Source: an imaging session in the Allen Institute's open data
# One arousal signal, four local versions: VIP interneurons across mouse visual cortex

When this mouse began to walk, VIP interneurons became active in four visual areas, as this cell type is known to do. But they did not act as one. Cells in the anteromedial area (AM) rose about two seconds before those in the rostrolateral area (RL). A series of gratings nearly silenced the cells of primary visual cortex (V1) while AM's cells stayed active. When the gratings ended, cells in the anterolateral area (AL) were intensely active for 40 seconds, in a motionless animal facing a blank screen.

One reading is that the areas share a signal about the animal's state, which each local circuit expresses with its own delay and combines with what it is seeing. The evidence comes from one session in one mouse, with one small imaging site per area. A difference between areas here could therefore also be a difference between patches of visual space, or between small samples of cells.

## The circuit and the experiment

VIP cells, named for the vasoactive intestinal peptide they contain, are inhibitory neurons concentrated in the upper cortical layers. Their main targets are other inhibitory neurons, the somatostatin cells, which restrain pyramidal neurons. An active VIP cell can thus release its neighbourhood from inhibition. Somatostatin cells inhibit VIP cells in return, so the two populations compete.

Other work has established what tips this competition in V1. VIP cells receive fast cholinergic input from the basal forebrain (see Fu and colleagues, 2015), and most are active during locomotion even in darkness (Pakan and colleagues, 2016). Large, high-contrast gratings favour somatostatin cells and suppress VIP cells, whereas faint gratings moving from front to back excite VIP cells (Millman and colleagues, 2020). This session allows V1 to be compared with three higher areas at the same moments.

A six-month-old male mouse, whose VIP cells made the calcium indicator GCaMP6f, stood head-fixed on a wheel for 69 minutes with no task or reward. It saw twelve minutes of small grating patches, then two minutes each of full-screen gratings, grey and black. Fifty minutes of moving dots on a dark background followed, in 2,024 one-second trials half a second apart. The dots filled a wide field, a small central patch, or both with conflicting directions.

Two planes per area, at nominal depths of 132 to 239 micrometres, were imaged 9.5 times a second. They yielded 75 distinct active cell bodies: 23 in V1, 17 in AM, 16 in AL and 19 in RL. Eleven cells appeared in two planes and count once, and silent cells are not counted. Activity is given as the percentage rise in fluorescence above baseline (ΔF/F), with the glow of surrounding tissue and stray screen light subtracted from the rise. The baseline still includes background signal, which shrinks the percentages, most of all in V1's dim cells, so sizes are best compared within an area. Somatostatin and pyramidal cells were not recorded, so every mechanism below is an inference.

## Movement recruits nearly every active cell, and AM goes first

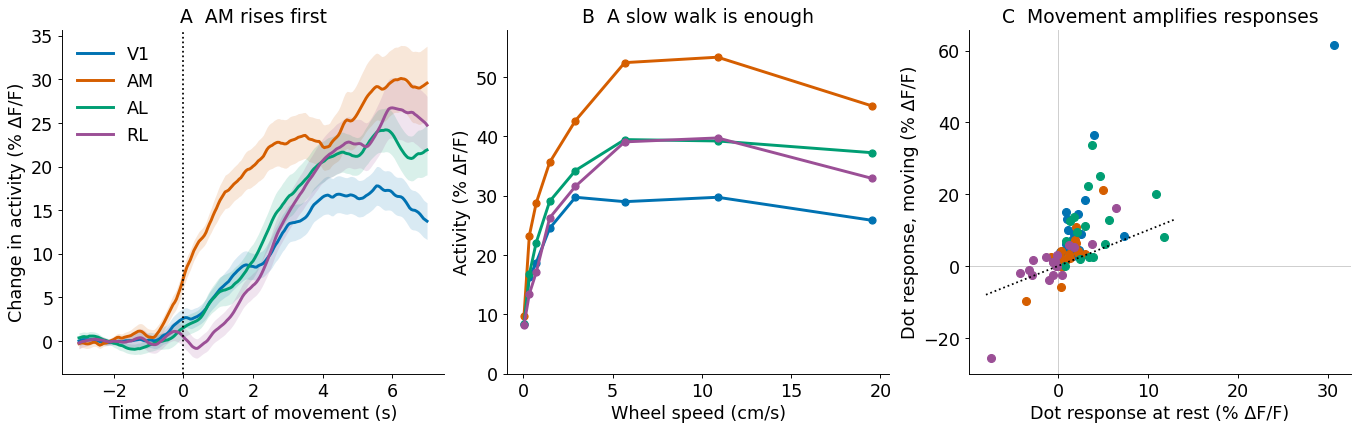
The mouse moved for 21% of the session, mostly in short bouts. Movement raised the activity of 66 of the 75 cells and reliably lowered it in none. The median cell went from 8% ΔF/F at rest to 29%.

The cells reported that the animal was moving much better than how fast (panel B). Mean activity was already 28% at 1 to 2 cm/s, reached 39% at 4 to 8 cm/s, and was 34% above 14 cm/s. The signal also endured. During one run of more than five minutes it slipped only from 44% in the first minute to 38% in the last.

The surprise was the timing (panel A). Over 50 starts from rest, AM reached half of its eventual rise in under a second. V1 took about 1.5 seconds, AL 2.3 and RL about 2.7. The pupil, for comparison, was half dilated at about 1.5 seconds. In the first second, AM rose more than the average of the other areas on 45 of the 50 starts.

AM led both before and during the dots, and among both strong and weak signals. Brain motion is an unlikely cause, since inactive bright specks in the same tissue changed by less than 2%, and downwards. The lead over V1 is the least secure, because the fine VIP processes between V1's cell bodies rose almost as early as AM's. The lag of AL and RL appeared in both cell bodies and processes.

Two seconds is far too long to be conduction time. One guess is that AM receives a prompt movement signal from frontal or retrosplenial cortex, while AL and RL wait for a slower build-up of acetylcholine, or must first overcome local inhibition.

## The shared signal is dense, sustained and follows arousal

At a typical resting moment, 13% of the cells were detectably active. During movement, 60% were. In the 51 cells with the cleanest signals, calcium transients lasted about a second and probably reflected bursts of spikes. Movement raised their rate from about 5 to 12 a minute, and their size from 34% to 44% ΔF/F. But these transients rode on a plateau that lasted for seconds and made up about 70% of the rise with movement. Many cells therefore seem to switch from occasional bursts to sustained firing.

During the dots, movement and pupil size predicted 31% of the median cell's variance in held-out stretches of time. The stimulus predicted only 1 to 2%. Pairs of cells in different areas were almost as correlated as neighbours, at 0.33 against 0.41. Once behaviour and stimulus were accounted for, the correlations fell to 0.08 and 0.18. Most of what the areas share is thus visible in the animal's behaviour, and most of the remaining coupling is local.

Under the steady illumination of the small patches, population activity tracked the pupil with a correlation of 0.82, and of about 0.3 within periods of rest. Pupil size itself did not seem to drive the cells. The black screen nearly tripled the pupil's diameter, yet resting activity stayed at about 14%, its level late in the preceding grey period. Pupil and VIP cells most likely follow a common arousal input.

## Trial by trial, wide dots excite cells that gratings suppress

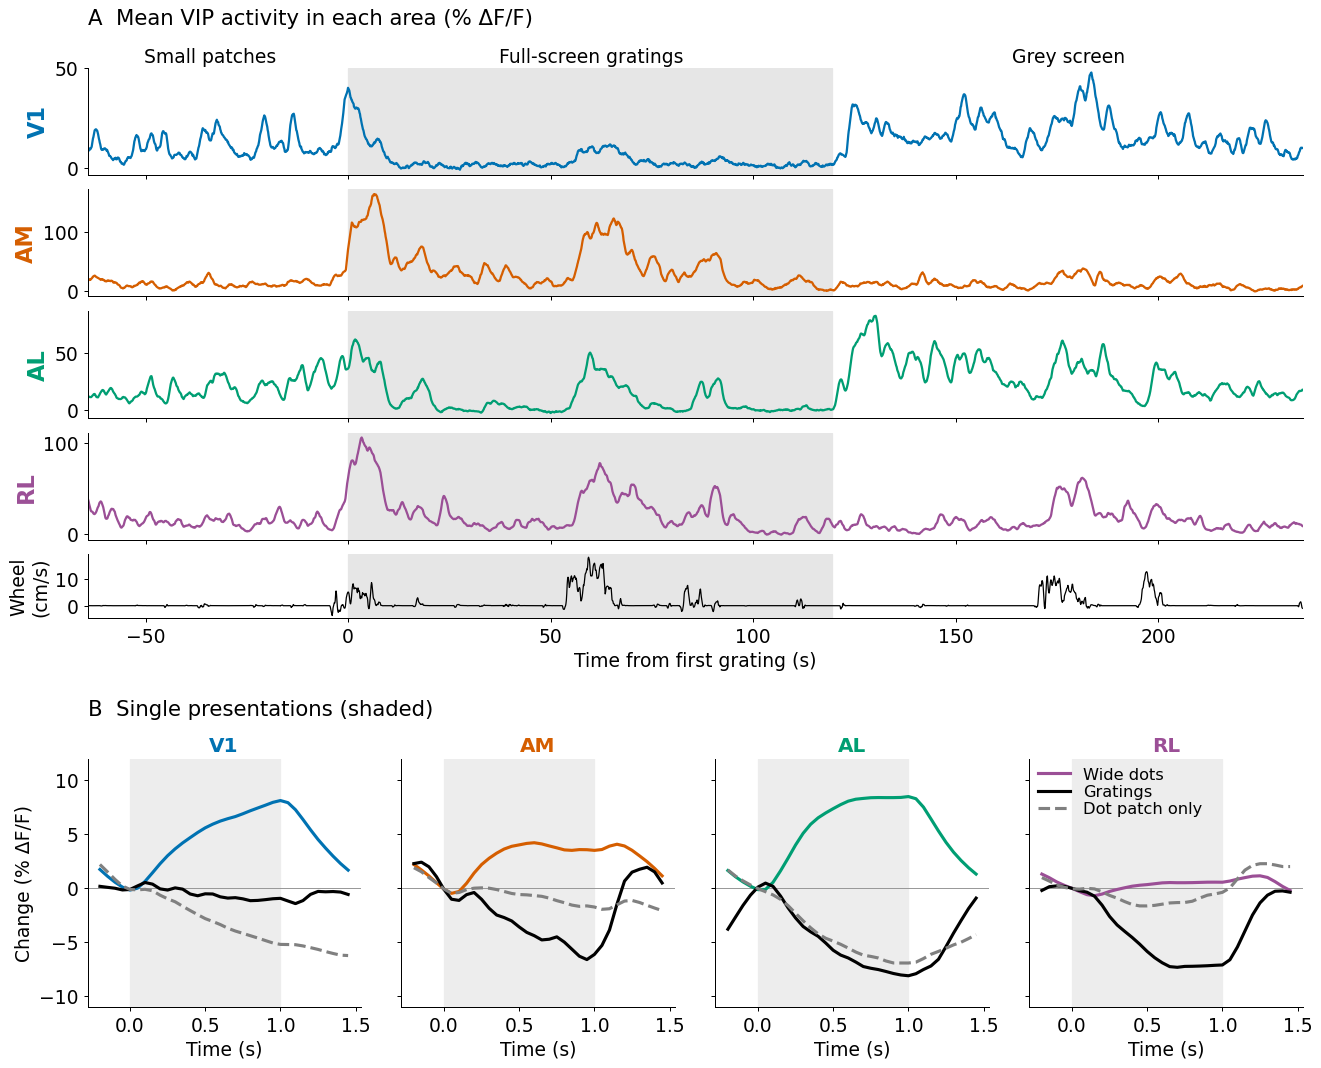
Measured against the brief gaps between trials, the two full-screen stimuli had opposite effects (panel B). Activity fell during each grating in 40 cells and rose in only one. Wide-field dots excited 50 cells, including all 16 in AL, 20 of 23 in V1 and 10 of 17 in AM. Twenty-four cells showed both effects, 13 of them in AL. When only the small patch appeared, activity in V1 and AL decayed from the previous trial (dashed lines). In V1, a large stimulus is therefore not enough to silence VIP cells. In AL, the brief responses to dots rode on a slower suppression, described in the last section.

The dots did not need to move together. Incoherent dots gave a mean response of 4.5% ΔF/F, close to the 5.5% for fully coherent horizontal motion and well above the 0.8% for vertical. Movement of the animal raised the mean response from 1.9% to 6.7%. In panel C of the first figure, most cells lie above the dotted line of equality. Some of that gain may come from the indicator, which reports added spikes more strongly in an already active cell.

In V1, locomotion is known to boost VIP responses to small gratings but hardly to large ones (Dipoppa and colleagues, 2018). Wide dots here behaved like a small or faint grating. A plausible reason is that scattered dots excite VIP cells without giving somatostatin cells the continuous, aligned contrast that recruits them best. The dots also brightened a dark screen, however, so part of the response may be to light.

RL was the exception. Wide dots excited only 4 of its 19 cells and lowered activity in 8. Seven RL cells instead climbed late in trials in which the wide field stayed dark. They may have been released from suppression, or may respond to darkness or to the small patch. These trials cannot separate those possibilities.

## Gratings split the areas, and AL rebounds

V1's cells barely dipped during individual gratings because they had almost no activity left to lose. The whole two-minute series shows this (panel A above, where each area has its own scale). With the mouse at rest, V1 activity fell from about 15% during the small patches to 1.4% during the gratings. AL fell from 19% to about 2%.

AM and RL escaped this lasting shutdown, at 24% and 18% against 19% and 22% before. Their cells dipped during each grating but sprang back in the half-second gaps.

Running only partly rescued V1. In one bout during the gratings, AM reached a mean of 79%, while V1 rose to just 7%, still below its usual resting level. In a bout on the grey screen, with the same pupil size, the two were nearly equal, at 23% and 26%. Visual input can apparently hold down one area's cells during movement while another's respond in full.

When the gratings stopped, AL overshot. Its cells averaged 68% between five and ten seconds later, and remained at about 40% or more until 40 seconds had passed. Eleven of the 16 cells more than doubled their earlier resting level. The first half minute averaged about 49%, whereas no other resting half minute in the session exceeded 28%. The wheel was still, the pupil was small, and AM and RL were quiet, which argues against general arousal. V1 recovered with only a modest overshoot.

One possible explanation is that two minutes of strong drive fatigued the inhibition onto AL's VIP cells, leaving them unopposed afterwards. If so, the area would pass through a period of disinhibition after strong stimulation. The transition occurred only once, so this is a single observation.

## Walking can tilt the population towards front-to-back motion

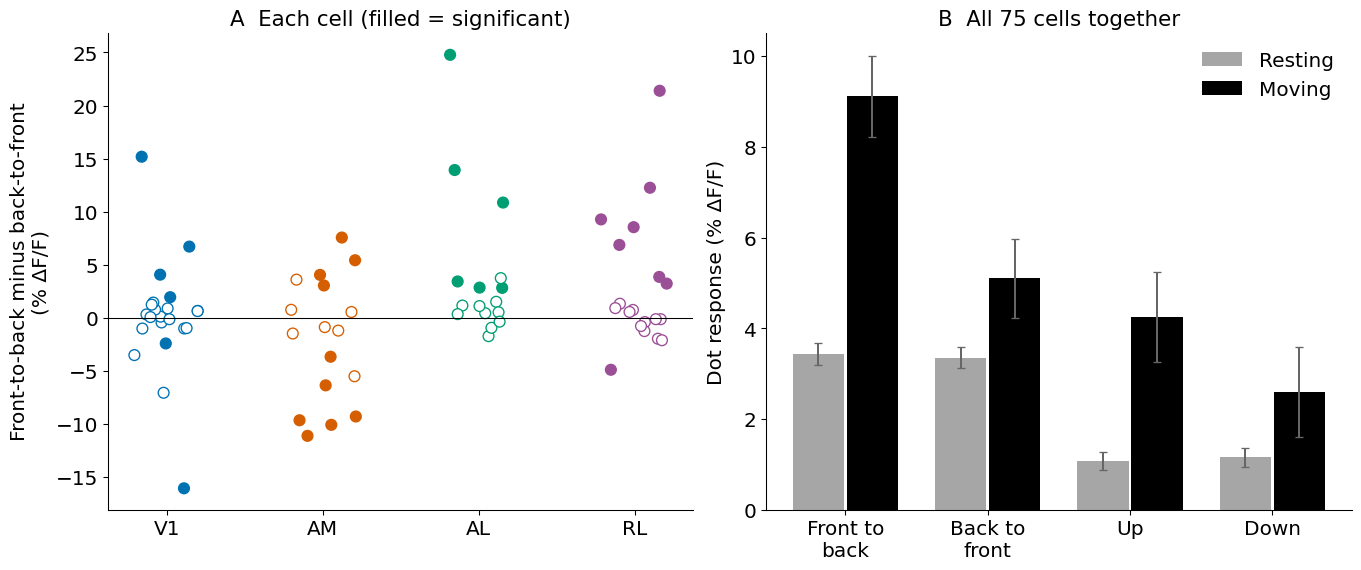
Although the stimulus explained little of their total variance, 54 cells distinguished the direction of the wide dots. The population identified which of four directions had been shown on 59% of held-out trials, where chance is 25%. Horizontal motion was more effective than vertical in 65 cells, with mean responses of 4.5% and 1.7% over fully and partly coherent dots together.

Thirty cells reliably preferred one horizontal direction (panel A). In AL and RL together, 13 preferred front-to-back motion, the direction in which the world streams past a walking mouse, and only one preferred the reverse. V1 split four to two the same way. AM was mixed, with four preferring front-to-back and six back-to-front. Preferences were stable between the two halves of the dot period (correlation 0.75). They weakened by about 40% when only 60% of the dots moved together.

At rest these preferences cancelled, and both horizontal directions evoked 3.4% across the population (panel B). When the mouse was already moving, front-to-back motion evoked 9.1% and the reverse only 5.1%. This change in balance (p = 0.002) appeared in both halves of the dot period, and in short bouts as well as the long run. The boost was not exclusive to forward flow, since the weak response to upward motion also grew, about fourfold.

Most of the tilt came from the noisier motion. With 60% of the dots moving together, the two directions evoked 11.5% and 4.8% in the moving mouse. With fully coherent dots they evoked 8.7% and 6.8%, a difference that could be chance. Only RL shifted reliably with both kinds of dots.

The eyes drifted with the dots on 86% of horizontal trials, so eye movement is a real rival. Allowing for eye drift, saccades and changes in speed left the preferred direction unchanged in 29 of the 30 cells, although drift and dot direction were too closely linked to separate fully.

Millman and colleagues found that virtually all V1 VIP cells responded to faint gratings only at or near the front-to-back direction. With dots the bias was much weaker, and it depended on area and behaviour. It may be inherited: the front-to-back bias of RL neurons depends partly on direction-selective circuits in the retina (Rasmussen and colleagues, 2020). Locomotion could strengthen that pathway, so that disinhibition is greatest when a weak motion signal matches what walking predicts. The dots were never coupled to the wheel, so this session does not test prediction directly.

## AL's cells are least active for stimuli along a horizontal band

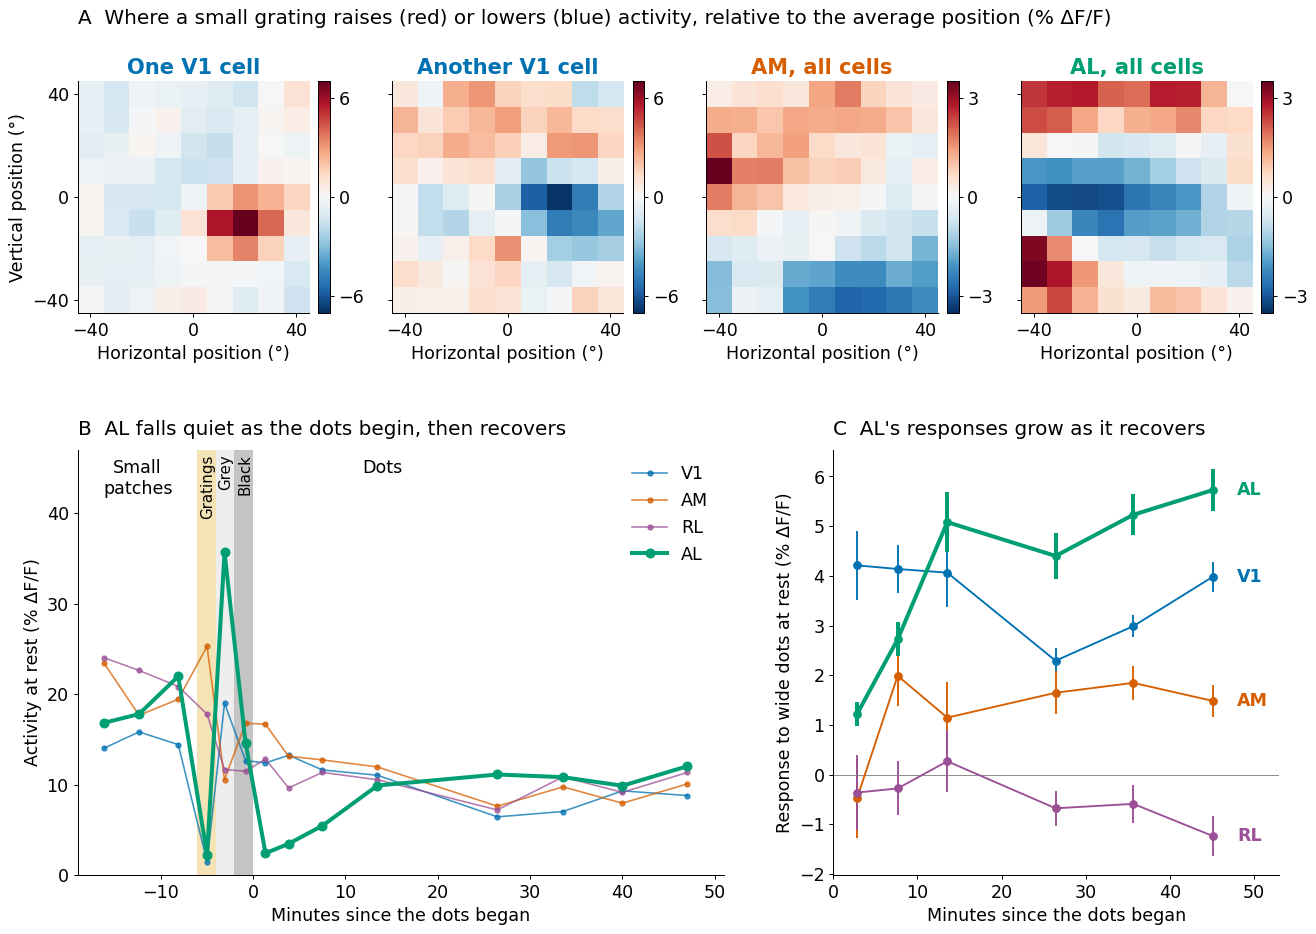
Small gratings revealed reliable receptive fields in 56 cells (panel A). In V1 they were compact, and neighbours could have opposite signs: the dominant effect was a rise in ten cells and a fall in six. In AM it was usually a rise.

AL had a different layout. Gratings at mid-height on the screen lowered its activity along a band about 30 degrees tall and 70 degrees wide, while gratings near the top or bottom raised it. Eleven of its 16 cells showed this contrast, and the map repeated between the two halves of the mapping period (correlation 0.88). Because patches followed one another without pause, these rises and falls are relative to the average position.

Such a map would arise if inhibition dominated wherever the local pyramidal cells are best driven, while excitation reached the VIP cells from a wider region. They would then disinhibit their patch of cortex when something appears outside its own part of the scene. That reading remains a guess.

The central dot patch, in contrast, gave no sign of a signal for conflicting motion. No cell was tuned to its direction when it appeared alone. Adding a conflicting patch to the wide field enhanced no cell and reduced the response of four. This is weak evidence of absence, since most excitatory fields lay off the screen's centre, by about 20 degrees in V1.

## AL falls quiet when the dots begin, then slowly recovers

Although single trials of dots excited AL's cells, the series as a whole at first shut them down (panel B above). Their resting activity dropped abruptly from 15% on the black screen to 3% in the first five minutes, almost as low as under the gratings. The other three areas changed little. AL then crept back to about 10% within a quarter of an hour, and stayed there.

Its responses grew as it recovered (panel C). At rest they nearly tripled, from 1.9% in the first ten minutes to about 5.5% in the last ten. Ten of its 16 cells grew reliably, against four of the other 59. AL's activity during movement also rose, by about 40%, returning to roughly its level before the gratings. There was no general habituation elsewhere. V1's response began and ended at about 4%, with a temporary dip after the long run midway through. From one trial to the next, repeating a direction did not weaken the population's response either.

Rising arousal does not explain the growth, because the resting pupil was slightly smaller at the end. Optical drift does blur the comparison between areas. Resting fluorescence fell by 20% in AL and by 40 to 50% elsewhere, and relative to their own fading brightness the responses of V1 and AM also grew. What sets AL apart is its initial suppression.

The recovery could reflect the visual system adapting to light after the black screen. It could also share a cause with the rebound after gratings: wide stimuli may recruit inhibition onto AL's VIP cells that weakens with prolonged use. That guess predicts that somatostatin cells in AL, or their synapses onto VIP cells, should fade over the same minutes in which the VIP cells regain their strength.

